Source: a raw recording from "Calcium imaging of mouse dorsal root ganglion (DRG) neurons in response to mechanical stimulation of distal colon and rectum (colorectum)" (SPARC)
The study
The authors image mouse dorsal root ganglia (DRG), ex vivo and still connected to the distal colon and rectum, to characterize how colorectal sensory neurons respond to mechanical stimuli and to chemicals (acidic hypertonic solution, inflammatory soup), and where those neurons lie in thoracolumbar and lumbosacral ganglia.

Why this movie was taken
It is one of many recordings, across mice, ganglia and stimuli, made to find responding neurons. This one is the L5 DRG of a 17.2-week male, saline group. VGLUT2 sensory neurons express GCaMP6f (brighter when calcium rises). Going by the file name, the stimulus is probably graded colorectal distension (15 to 60 mmHg steps); onset times are not recorded. "Lyr2" may mean a second focal layer (unsure). Only a small share of a ganglion's neurons serve the colon. Top: widefield fluorescence, reduced in size. Bottom: same field, aligned, each spot's rise over baseline relative to its surroundings (black none, white 4%), lightly smoothed; it hides field-wide changes, and movement, focus shifts or debris can light it up. Rings or crescents there are probably dust. 175 frames, one in 12 kept, about 35 s (estimated); brief events can be missed. Scale not recorded. Not chosen for its content; may be uneventful.

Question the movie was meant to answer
Do any neurons in this ganglion change their calcium signal during the recording, and if so which and when?

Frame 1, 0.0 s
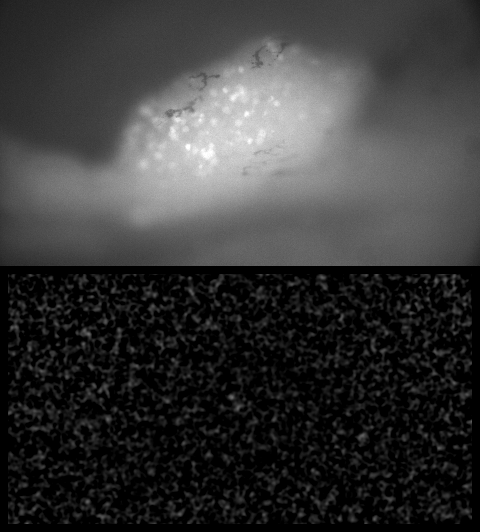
This L5 dorsal root ganglion houses the cell bodies of sensory neurons, each with one axon that splits toward the periphery and the spinal cord. When colorectal wall stretch opens mechanosensitive channels in a colonic ending, spikes travel along the axon and can invade the soma, where voltage-gated calcium channels admit calcium. GCaMP6f binds it and brightens within tens to hundreds of milliseconds, then fades over about a second or longer as calcium is cleared, so spike trains appear as prolonged rises. The experiment probably asks which somata respond to graded distension. Few are expected to, because in mouse most colorectal afferents enter through thoracolumbar and L6–S1 ganglia, while L5 mainly serves the hindlimb.

At the start the ganglion looks quiet. Dozens of round VGLUT2 somata stand out over a diffuse glow from deeper, out-of-focus cells and fibres; their unequal brightness probably reflects differences in GCaMP expression, depth and resting calcium, and does not by itself show firing. Dark branched patches on the capsule are probably pigment cells or small vessels. The change map holds fine grain inside and outside the ganglion alike, and a slightly brighter speck among the somata is too weak to call a response.

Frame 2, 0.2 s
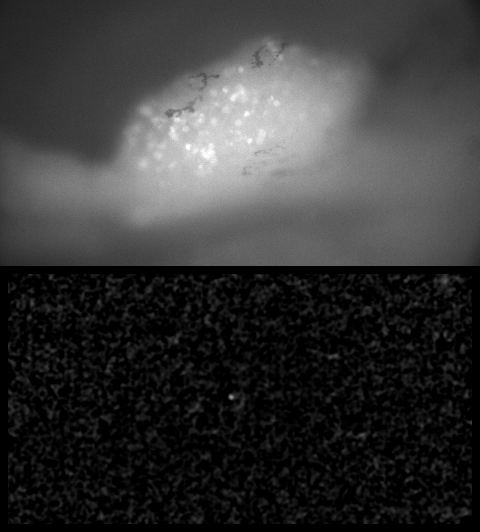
One neuron is probably already carrying a small calcium rise. A compact spot now stands clear of the grain in the change map, in the middle of the soma-rich zone. It lies where the faint speck was at the start, so that speck, which I called too weak to count, now deserves watching. The rise is only about 2%, too little to see clearly in the raw fluorescence. The spot is narrower than most somata here, so it may be a small neuron, the upper edge of a deeper one, or a short stretch of axon.

If it is real, a few spikes admitting calcium into one cell could do this within 0.2 s, which suits GCaMP6f. Because the signal is already raised, the firing may have begun before the recording. Spontaneous firing is as plausible as a colonic response, since the stimulus time is unknown. The other somata keep the same sharpness, so a focus shift is unlikely, and none shows a clear local rise.

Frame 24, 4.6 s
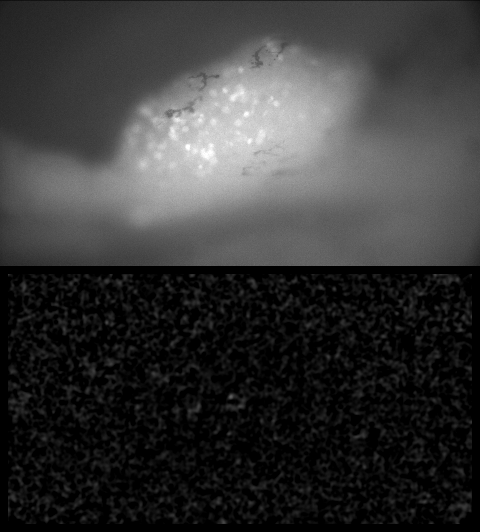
One neuron has probably fired a burst and cleared most of the calcium it took in. Its fluorescence climbs from the start, peaks at about 1.0 s some 4% above its level at 4.6 s, stays close to that until 2.0 s, loses most of the gain by about 3.2 s and then levels off. A small bright point appears at the same place in the raw fluorescence and fades with it. A plateau of about a second followed by a slower fall suits repeated spikes, then clearance through pumps, exchangers and mitochondria.

The spot stays compact and does not move. A faint arc beside it, probably part of a ring cast by fixed dust, hardly changes while the spot rises and falls, and sharpness across the ganglion stays steady, so neither dust nor refocusing explains the transient.

No other soma shows a lasting local rise, so the ganglion shows no sign of a shared response. Whether colonic stretch or spontaneous firing drove this cell is unknown.

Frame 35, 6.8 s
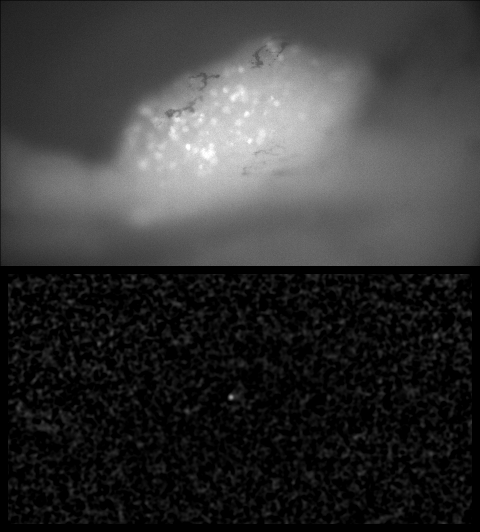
The neuron that fired at the start has not fully returned to rest, and its calcium is beginning to climb again. Its spot never disappears from the change map between 4.6 and 6.4 s, so some calcium from the first burst, or sparse continued firing, probably remains. From about 6.4 s the signal rises in both the change map and the raw fluorescence and is still rising at 6.8 s, as expected if spikes are resuming before the earlier load is cleared.

A small bump at about 5.0 to 5.6 s is less certain. It coincides with a slight shift of the tissue, which also draws faint streaks across the soma-rich zone, and it is no larger than some fluctuations elsewhere in the ganglion.

No other VGLUT2 soma rises and holds, so there is no sign of several afferents being recruited together, as strong distension might do.

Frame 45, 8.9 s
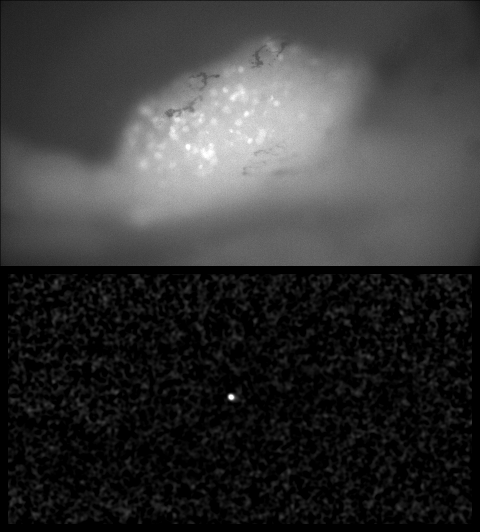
The same small neuron is now probably firing more strongly than before, and its calcium climbs to the highest level so far. Its fluorescence rises from about 6.4 s and peaks near 8.4 s, about 6% above where the climb began and clearly higher than the first transient. The change map reaches the top of its range by about 7.8 to 8.2 s, and a small bright point stands out at the same place in the raw fluorescence. The spot is compact and fixed, the faint arc beside it has not grown with it, and neighbouring somata stay steady, which argues against tissue shift or refocusing.

A build-up over about two seconds suits repeated spikes whose calcium entry outpaces clearance. The map saturates at 4%, but the raw fluorescence suggests that the rise has ended by 8.9 s and may just be turning down. Whether colonic stretch drives this, or the cell fires spontaneously, remains open; no other soma joins it.

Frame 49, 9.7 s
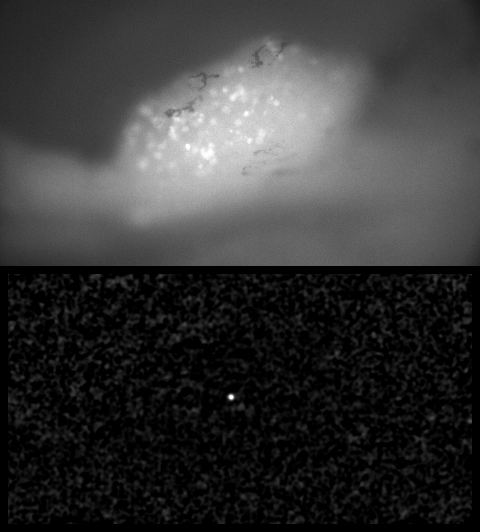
The active neuron probably keeps firing, but calcium entry no longer keeps up with clearance. Its spot stays at or near the top of the change map's range, which hides changes above 4%. In the raw fluorescence, however, the signal has slipped by roughly a quarter of its peak between 8.4 and 9.7 s. The small bright point persists at the same site.

After a single brief burst, GCaMP6f fluorescence would be expected to drop faster than this, so spikes are probably still arriving at a lower rate and replacing part of the calcium being removed. A large load that the cell clears slowly could look the same.

The faint arc beside the cell changes as the tissue shifts slightly, while the main spot stays put. No other soma rises and holds, so activity remains confined to one cell, and its trigger is still unknown.

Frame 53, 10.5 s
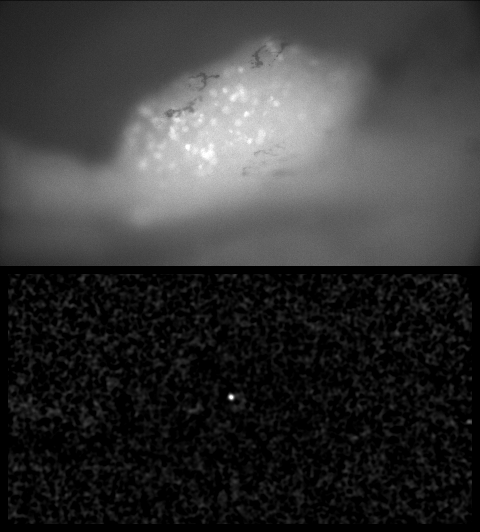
The same neuron keeps much of its calcium raised, and the decline that began after 8.4 s has slowed. In the raw fluorescence the signal slips only slightly between 9.7 and 10.5 s and remains at about two-thirds of its peak, with a small bright point still visible. The change map is near the top of its range throughout and cannot show so small a fall.

The signal has now stayed above half of its peak for about three seconds. That is longer than GCaMP6f would be expected to stay high after one brief burst, so continuing spikes probably keep calcium entry almost in step with clearance. Slow release from internal stores or poor clearance in a stressed cell could also hold it up.

No other soma joins in. The weak haze beyond the soma-rich end and a speck at the far border of the field have no cell shape, so I do not count them as responses. A prolonged discharge would suit a slowly adapting stretch afferent, but spontaneous firing fits equally well without a stimulus time.

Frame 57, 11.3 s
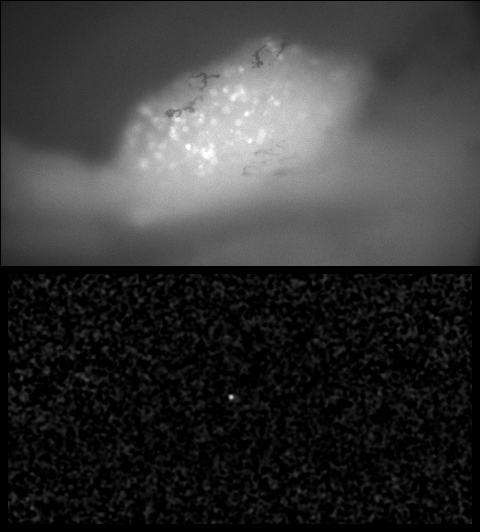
The active neuron's calcium now falls faster, as if its firing has slowed sharply or stopped and clearance has overtaken entry. In the raw fluorescence the signal is level until about 10.7 s, then loses about a third in 0.6 s and reaches roughly half of its 8.4 s peak by 11.3 s. The change map drops out of its saturated range over the same interval, and the bright point becomes harder to pick out.

A fall this quick suits GCaMP6f reporting calcium extrusion and uptake after a drop in firing, and makes a permanently calcium-loaded, damaged cell less likely. The tissue shifts slightly at about 11.1 to 11.3 s, and the haze beyond the somata fades then, so movement may contribute a little.

This cell has fired again before its calcium was fully cleared, so only a continued fall would mark the end of the discharge. No other soma rises, and the trigger remains unknown.

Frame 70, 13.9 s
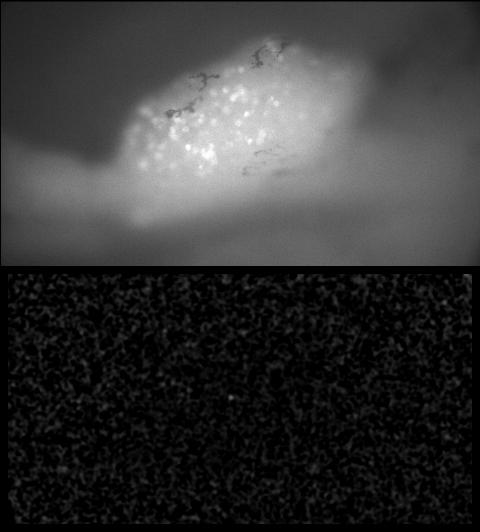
The active neuron's calcium is draining back toward baseline, which suggests its discharge has slowed greatly or stopped. The fall pauses at about 11.5 to 12.1 s, then continues steadily, and by 13.9 s the spot is only a faint remnant, at about a quarter of its 8.4 s peak in the raw fluorescence. It does not move or break into a crescent. The pause could mark a few late spikes, but small tissue shifts occur then, and fluctuations of that size appear elsewhere in the ganglion.

Counted from the peak, the decline has taken more than five seconds. GCaMP6f can follow separate spikes in mouse DRG somata at up to 4 Hz [PMC6513768], so the indicator alone does not explain so slow a fall. It more probably reflects firing that tapered off, together with a soma clearing a large load through pumps, exchangers and mitochondria. A slow focus drift could also dim one small cell, but neighbouring somata and overall sharpness look unchanged. No other neuron responds, and without stimulus timing I cannot tell whether the firing followed colonic stretch.

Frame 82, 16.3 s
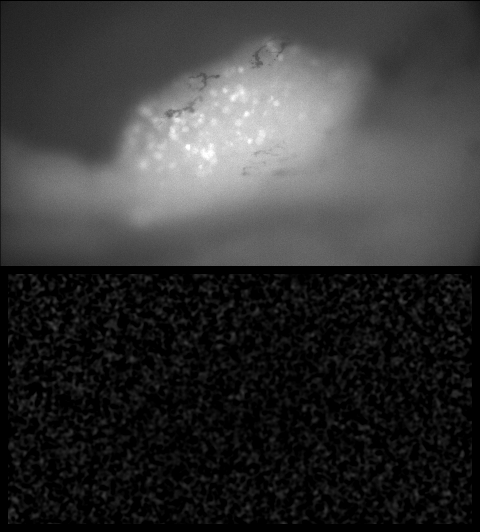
The active neuron has now cleared nearly all of its calcium load and fallen almost quiet. Its spot is still faint but distinct at 14.3 s and sinks into the grain by about 15 s. From 15 to 16.3 s the raw fluorescence levels off just above its eventual floor, so a small remnant of calcium or a few late spikes may persist.

From the climb that began near 6.4 s, this second discharge lasted about eight to nine seconds, with a build-up over about two seconds, a slow slide from its peak and a longer decline. The first, from the start of the recording to about 4 s, was shorter and weaker. Both suit spike discharges followed by calcium extrusion and uptake, and the near-complete recovery argues further against a damaged cell that cannot control its calcium.

A few isolated spikes could still hide below the noise. No other VGLUT2 soma rises, so no further neurons are visibly recruited, and the trigger stays unknown.

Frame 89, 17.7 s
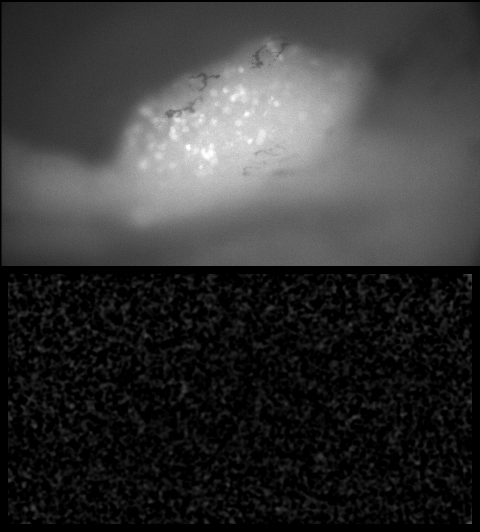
The ganglion stays essentially quiet, and the neuron that fired earlier loses the last trace of its calcium signal, which is gone by about 17.5 s. That supports a discharge that truly ended, with a few isolated spikes still able to hide in the noise.

From about 17.1 s, a second small cell may show a weak calcium rise. A faint, slightly elongated speck appears in the soma-rich zone, is strongest at about 17.5 s and is already weaker at 17.7 s. It is only about 1% in the change map and in the raw fluorescence, too little to see by eye. In recordings of this ganglion made during fluid flow along the colon lining, a soma at this same place brightens by about 2%, so a few spikes in that VGLUT2 cell could explain the speck.

The ganglion also shifts slightly by 17.7 s, and a bright soma edge moving against its surroundings would look similar, so I hold this as a candidate only. No group of neurons is visibly recruited.

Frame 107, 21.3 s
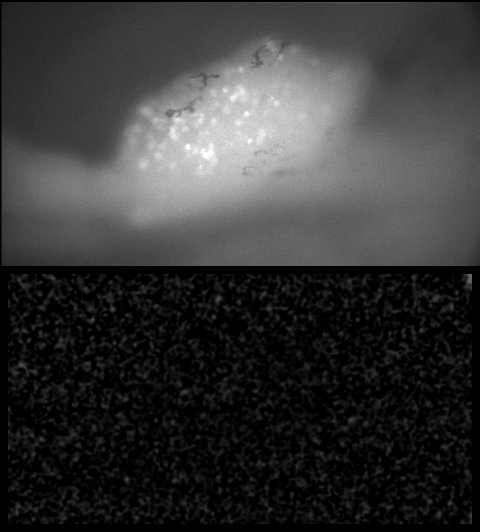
The neuron that fired earlier probably becomes active again, though only weakly. A small compact point returns at exactly its site from about 19.3 s, is strongest at about 19.5 to 20.1 s and fades over the next second. The raw fluorescence there rises by a little over 1%, which almost nowhere else in the ganglion does at that time, and the tissue is steady. A few spikes could admit this much calcium, far less than in the two earlier discharges. The cell had been quiet for only about two seconds.

The faint elongated speck seen at 17.1 to 17.7 s is lost in the grain by about 18.3 s and does not fill out, so it was a very brief, weak rise in another cell or the effect of a slight tissue shift. The brightening at the far corner of the field lies outside the ganglion and is probably an edge effect.

Three active periods at uneven intervals and of unequal size do not suggest a regular rhythm. Repeated distension steps, adaptation of the ending, or irregular spontaneous firing could each give this pattern, and without stimulus times they cannot be told apart.

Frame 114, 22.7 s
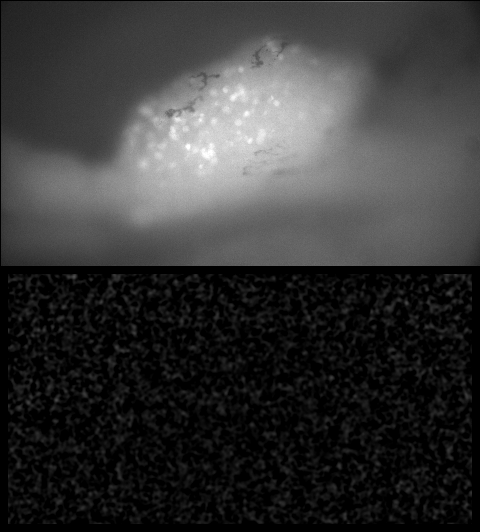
The ganglion is quiet again: no VGLUT2 soma holds a calcium rise above the grain between 21.3 and 22.7 s, and the neuron that was active earlier has returned to rest after its weak rise at about 20 s. The corner brightening outside the ganglion fades by 22.5 s without any soma changing, which supports reading it as an edge effect. Faint open arcs among the somata at about 21.9 s also vanish by 22.7 s as the tissue steps slightly, so they are probably dust and not cells.

The quiet is still short, under two seconds, so it does not show that the cell has stopped firing for good. Its resting membrane potential is probably below spike threshold, with too little calcium entering to lift GCaMP6f out of the noise; single spikes could still be missed. If colonic distension is being applied now, it is not visibly recruiting these somata, but without stimulus times the silence cannot be read as a failure to respond.

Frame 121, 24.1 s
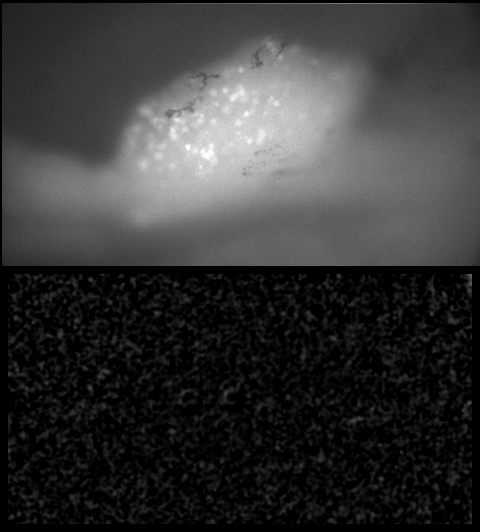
The ganglion's neurons stay quiet through 23.9 s, with no VGLUT2 soma holding a calcium rise above the grain. What changes at 24.1 s is probably the position of the tissue, not calcium in its cells. Two faint open crescents appear together among the somata, and a streak and a corner glow appear elsewhere, just as the alignment had to correct a shift of about a quarter of a typical soma's width. A soma loading with calcium should brighten as a filled, rounded spot, so fixed dust over moved tissue explains the crescents better, and no soma brightens there in the raw fluorescence. One crescent lies beside the neuron that was active earlier, but that cell itself does not brighten.

The ganglion is still attached to the colon, so a gut contraction or a distension step could have pulled it, but flow in the bath or stage drift would do the same. The movement therefore cannot be used as a stimulus time. The earlier active neuron has now shown no calcium rise for about three seconds. If the shift reflects colonic stretch, recruited somata should brighten soon after it.

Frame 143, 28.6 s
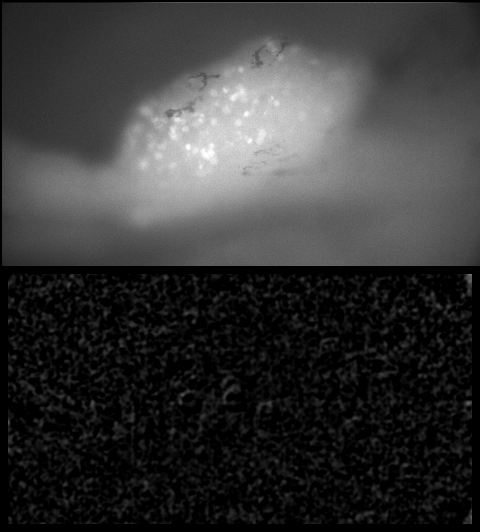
The ganglion's neurons remain quiet through 28.6 s, and the recruitment I said should soon follow a stretch-related shift has not appeared. No VGLUT2 soma fills in as a rounded spot in the change map or brightens in the raw fluorescence. In more than four seconds, GCaMP6f would have had ample time to report a sustained discharge, although single spikes or brief bursts could be missed.

The two open crescents among the somata persist and are slightly clearer by 27.8 to 28.6 s, which still suits fixed dust over displaced tissue. Because they stay, the tissue is being held in its new position and was not merely tugged for a moment. A held distension could do this, but so could relaxing tissue or stage drift, and the lack of recruited somata gives distension no support. The neuron that was active earlier has now shown no clear calcium rise for about seven to eight seconds.

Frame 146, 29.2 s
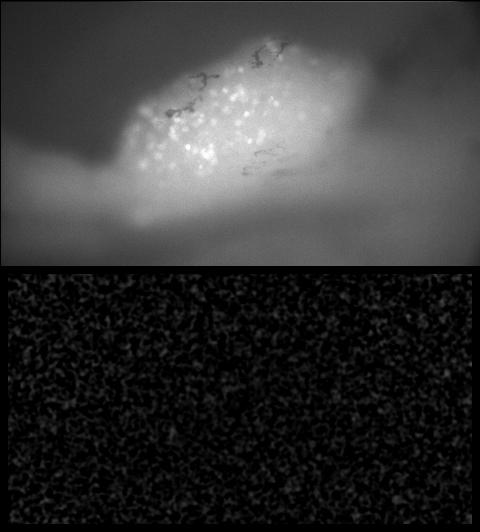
The ganglion has probably moved back to the position it held just before 24.1 s, while its neurons stay quiet. Both crescents among the somata are clear at 28.8 s, weaken together at 29.0 s and are gone by 29.2 s, as the alignment correction at the field edges also shrinks. Calcium clearance in separate cells would not be expected to end so abruptly and in step, so this supports dust over displaced tissue.

The displacement lasted about five seconds and then reversed. A gut contraction that relaxed, a distension that was released or a change in bath flow could each do this, and the frames cannot separate them. No VGLUT2 soma holds a calcium rise during the displacement or as it ends, so if the colon did pull on the ganglion, it drove no visible sustained firing here. The neuron that was active earlier has been silent for about eight seconds.

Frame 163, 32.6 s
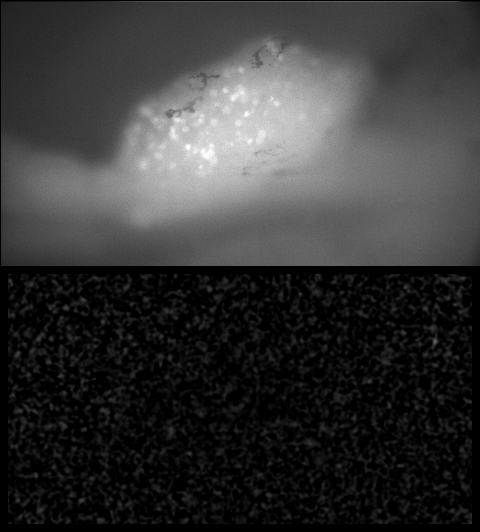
The ganglion's neurons stay at rest from 29.2 to 32.6 s. No VGLUT2 soma fills in as a rounded calcium rise, and the change map among the somata stays close to plain grain. A faint smear near the edge of the soma-rich zone overlies a dim soma and hovers at just under 1% without growing, so I do not count it as firing. A speck that recurs beyond the ganglion has no soma beneath it.

The crescents do not return, so the tissue has stayed near its earlier position for over three seconds. Neurons excited by the end of the displacement, as some afferents are when stretch is released, would have had time to show a sustained GCaMP6f rise, and none does. The neuron that was active earlier flickers by about half a percent at 30.0 s, no more than many other spots do, so I do not count it as a further burst. It has shown no clear calcium rise for about 11 seconds, and its earlier activity alone cannot separate a colonic stimulus from spontaneous firing.

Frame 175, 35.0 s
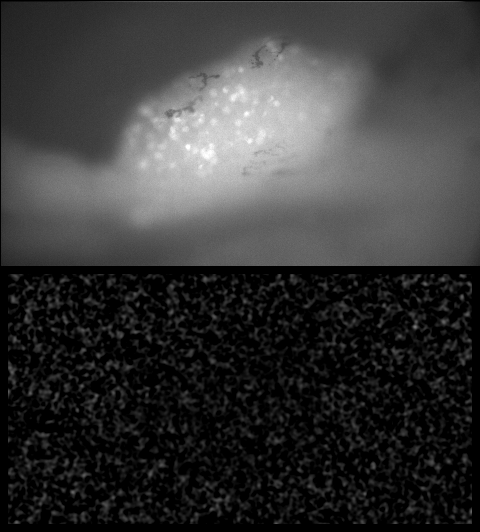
The ganglion ends the recording at rest, with no VGLUT2 soma showing a discharge between 32.6 and 35.0 s. The dim soma under the faint smear at the edge of the soma-rich zone has crept up by about 2% against its surroundings over the whole recording, without any step or burst. Slow movement in depth is the likelier cause, since other somata drift by similar amounts in either direction, though a slow calcium rise cannot be excluded. The stronger grain at 35.0 s covers tissue and background alike, so it is noise, not a shared calcium rise.

For the movie's question, one neuron probably changed its calcium: a first transient from the start to about 4 s, a larger one that climbed from 6.4 s, peaked near 8.4 s and was almost cleared by 15 s, and a weak one at about 19.3 to 21 s, with no clear repeat in the last 14 s. Such sparse activity fits the few colorectal afferents expected in L5, but spontaneous firing would look the same. Only matching these episodes to recorded distension steps could tell these apart.

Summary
The L5 ganglion holds cell bodies of sensory neurons whose endings lie far away, mainly in the hindlimb and, for a few, probably in the colon. Spikes that reach a soma open voltage-gated calcium channels, and GCaMP6f reports the calcium that enters. Over 35 s, one small VGLUT2 neuron probably fired in at least three episodes. It was already brightening at the start, peaked about 5% above its later resting level at 1 to 2 s and had lost most of that by about 4 s. From 6.4 s its calcium climbed again, peaked at about 7 to 8% near 8.4 s, slid slowly while firing probably tapered off, fell faster after 10.7 s and was almost cleared by 15 s. A weak rise of a little over 1% followed at about 19.3 to 21 s. Repeated spikes probably supplied the calcium, and pumps, exchangers and mitochondria removed it. A second soma may have risen faintly at about 17.5 s. From 24.1 to about 29 s the tissue shifted and returned, producing crescents but no filled, soma-shaped rise. The ganglion then stayed quiet to the end.

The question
The movie answers partly. One neuron probably changed its calcium signal: a compact spot brightens in the raw fluorescence as well as in the change map, stays fixed, and returns three times while neighbouring somata, sharpness and the arc of dust beside it stay steady. A similar dust ring lies at the same camera position in a distension recording of this ganglion's other focal layer, without such a spot, so dust does not explain the rise. The spot also stays flat in both recordings made during fluid flow along the colon lining. No other neuron shows a convincing rise, but brief or weak firing could be missed. Without stimulus times, the movie cannot show whether colonic distension caused the activity.

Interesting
1. The active neuron was barely visible at rest, and its spot is only about half as wide as a typical soma here. It may be a small neuron, the upper edge of a deeper one, or a stretch of axon, and choosing cells by resting brightness could miss it. Moderately sure; test by refocusing on the cell and by comparing activity-based with brightness-based selection.

2. Its largest response came early and its last was the weakest. In an earlier study with 5 s steps of 15, 30, 45 and 60 mmHg, only 7 of 791 colorectal afferents in the lumbosacral ganglia lay in L5, and all seven were high-threshold [PMC6513768]. Such a cell would be expected to respond more as pressure rises, so a simple rising staircase across this recording fits poorly, unless the ending adapted or the steps fell early. Low confidence; test by aligning full-rate traces to recorded pressure.

3. The faint speck at about 17.5 s lies on a soma that brightens by about 2% in both flow recordings. It might be a flow-sensitive cell that also fires a few spikes here, or a coincidence with slight tissue movement. Low confidence; test by repeating distension and flow on this cell with pressure and gut movement recorded.

